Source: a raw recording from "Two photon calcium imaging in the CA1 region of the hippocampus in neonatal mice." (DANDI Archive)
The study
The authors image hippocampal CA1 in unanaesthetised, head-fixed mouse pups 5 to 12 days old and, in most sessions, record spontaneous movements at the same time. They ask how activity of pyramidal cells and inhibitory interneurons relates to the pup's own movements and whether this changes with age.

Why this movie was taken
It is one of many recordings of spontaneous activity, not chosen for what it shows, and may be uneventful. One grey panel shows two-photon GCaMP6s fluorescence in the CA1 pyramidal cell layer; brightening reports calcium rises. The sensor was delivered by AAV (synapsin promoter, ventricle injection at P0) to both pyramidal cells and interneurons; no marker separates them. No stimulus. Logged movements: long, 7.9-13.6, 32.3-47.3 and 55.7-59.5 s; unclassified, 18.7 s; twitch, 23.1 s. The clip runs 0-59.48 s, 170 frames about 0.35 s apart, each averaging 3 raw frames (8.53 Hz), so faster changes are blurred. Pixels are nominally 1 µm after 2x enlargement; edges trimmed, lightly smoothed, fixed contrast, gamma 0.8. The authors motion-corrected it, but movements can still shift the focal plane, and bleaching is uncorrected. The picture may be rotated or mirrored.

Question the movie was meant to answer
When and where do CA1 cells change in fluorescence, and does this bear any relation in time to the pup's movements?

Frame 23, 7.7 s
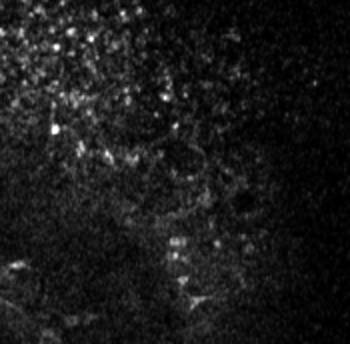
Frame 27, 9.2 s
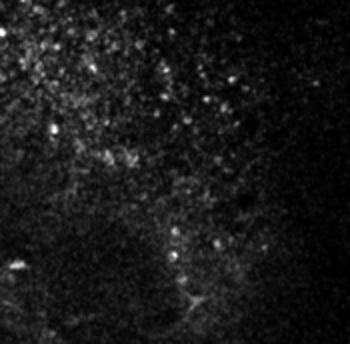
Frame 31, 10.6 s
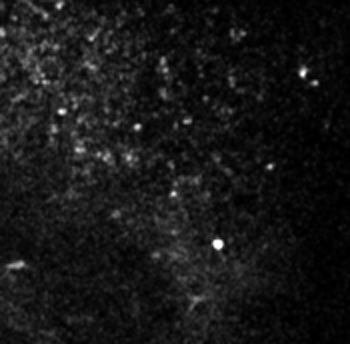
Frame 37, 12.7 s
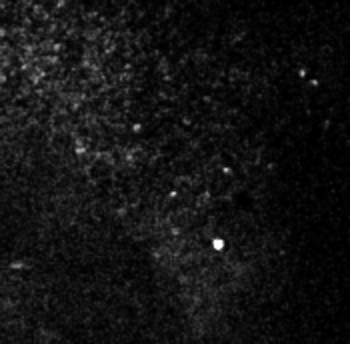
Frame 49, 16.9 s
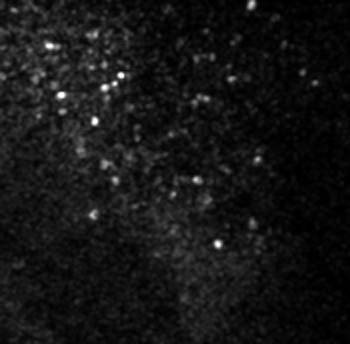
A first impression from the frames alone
One cell is active shortly before or at the start of all three long movements. Seen: a spot at the same place is bright at 7.7-9.2 s (movement logged at 7.9 s). It is bright again at 32.0 s (movement at 32.3 s) and gone by 33.4 s. The notes record an abrupt onset at 53.8 s, and it is bright at 54.2 s and weaker at 56.0 s (movement at 55.7 s). A fourth episode at about 20.1-21.8 s precedes no long movement, only the 23.1 s twitch by more than 2 s. Inference: this cell may receive motor-preparatory or arousal-related input, or respond to small unlogged tensing. Leads vary from near zero to about 2 s and there is one false alarm, so chance or a depth shift before movement remains plausible.

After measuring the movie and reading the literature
One hippocampal cell lights before three pup movements
In a one-minute recording from a 9-day-old mouse pup, one of about 196 measured spots, a hippocampal cell, brightened 1-2 seconds before each of three long movements. It also brightened once with no long movement following, and with so many cells and so few movements this may well be coincidence.

The decisive test, aligning this cell to every long movement of its session, cannot be run: only 510 of 12,500 raw frames are here. What follows rests on three movements.

The cell is real. Between the dense cluster and the dark region, a soma-sized spot is dark except for four bouts. Each has the shape of a GCaMP6s transient: a rise within one or two 0.35 s frames and a decay of a few seconds. First high frames are at 7.0 s (second step at 8.45 s), 20.1, 30.3-30.6 and 53.85 s. Long movements begin at 7.9, 32.3 and 55.7 s, so leads are about 0.9, 1.7-2.0 and 1.9 s, correcting the reader's near-zero second lead. The footprint repeats (correlations 0.83-0.96).

Image motion does not readily explain it. Residual lateral shift was within about 0.2 px, neighbours do not change together, and a noise-texture index rises at the logged movements but not at the cell's onsets. The index is also raised at 52-54 s, so unlogged motion before the third movement is possible, and axial motion cannot be measured. Frame averaging blurs onsets by one frame and cannot make these leads; the brightest pixels are clipped, which affects peak size only.

Whether the timing means anything is a matter of counting. This is 1 of 196 spots active in the 2.2 s before 3 of 3 long movements. With that window fixed, chance gives such a cell in 0.6-5.7% of nulls, which speaks against coincidence. But the window, lag sign and cell were picked after looking: allowing any 2.2 s lag window raises this to 15-40%. At 1 or 1.5 s no cell passes, at 4 s the P is 0.094, and the cell precedes only 3 of 5 logged movements of all types. One of four transients has no long movement after it, and the first sits in a population rise from about 4.5 s. The population gives 28, 9 and 1 onsets before the three movements, where 9 are expected. None of four other movies shows a clear excess, with little power.

I infer a spontaneous transient train matched by chance (about 65%), with a state-linked cell the main rival (about 22%); no mechanism was tested. Corollary discharge is unlikely on the source paper's own argument about timescale.

The nearest paper opened is the source, PMC9363116. The passages read do not describe this cell, but report an unexplained population rise about 1 s before movement at P12. A single possible P9 example would be a minor addition.

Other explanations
1. State- or arousal-linked CA1 activity that tends to precede long movements, about 22%. For: real transients, 3 of 3 long movements, low fixed-window P. Against: 1 of 4 transients not followed, no consistent population effect, 0 of 4 other movies with a clear excess. State was not measured, so this mechanism is untested.
2. Response to small unlogged movement before the scored onset, about 10%. For: texture raised at 52-54 s, manual piezo scoring. Against: texture flat around 30.3 s and 7.0 s. The piezo trace is not available, so untested.
3. Focal-plane shift bringing the cell into view, about 3%. Against: abrupt onset with multi-second decay, neighbours unchanged, residual shift within about 0.2 px. Axial motion cannot be measured directly in one plane.
4. Two overlapping cells giving different episodes, about 5% and not exclusive of the others; the 7.4 s footprint is weaker and more structured.

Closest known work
Nearest, PMC9363116 (opened): same preparation and question; a small population rise about 1 s before movement at P12. Differs: population average at P12, not one cell at P9. What would be left as new is only a single early example at P9, which is not established here.
PMC9762703 (opened): CA1 imaging in pups; states that sharp waves often follow twitches, and discards movement periods with z-drift. No pre-movement cell in the passages read.
PMC5383702 (opened): adult M1 and V1 population calcium rises about 50-150 ms before movement. Other areas, adult, much shorter lead.
PMC10217913 (search result only): somatosensory-evoked early sharp waves in neonatal rat; the opposite order.
Vinck et al. 2015 is cited by the source paper and was not opened.

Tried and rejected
Focus shift or motion-correction artefact: not supported, axial motion not measurable. Duplicated frames: none. Different cells on different occasions: centroids and footprints match, two overlapping cells not fully excluded. Population-wide pre-movement rise: inconsistent over three onsets, no clear excess in 4 other movies. Narrow windows of 1-1.5 s and the test on all five logged movements both came out empty. Fixed-window significance not accepted at face value because window and cell were chosen after looking. Averaging 3 raw frames blurs onsets by about 0.35 s but cannot create transients of several seconds or leads near 2 s; the choice of a 4% excerpt could have produced a chance 3/3. The onset detector recovered the four main onsets but merged the 8.45 s step into the first. Most literature searches returned little relevant.

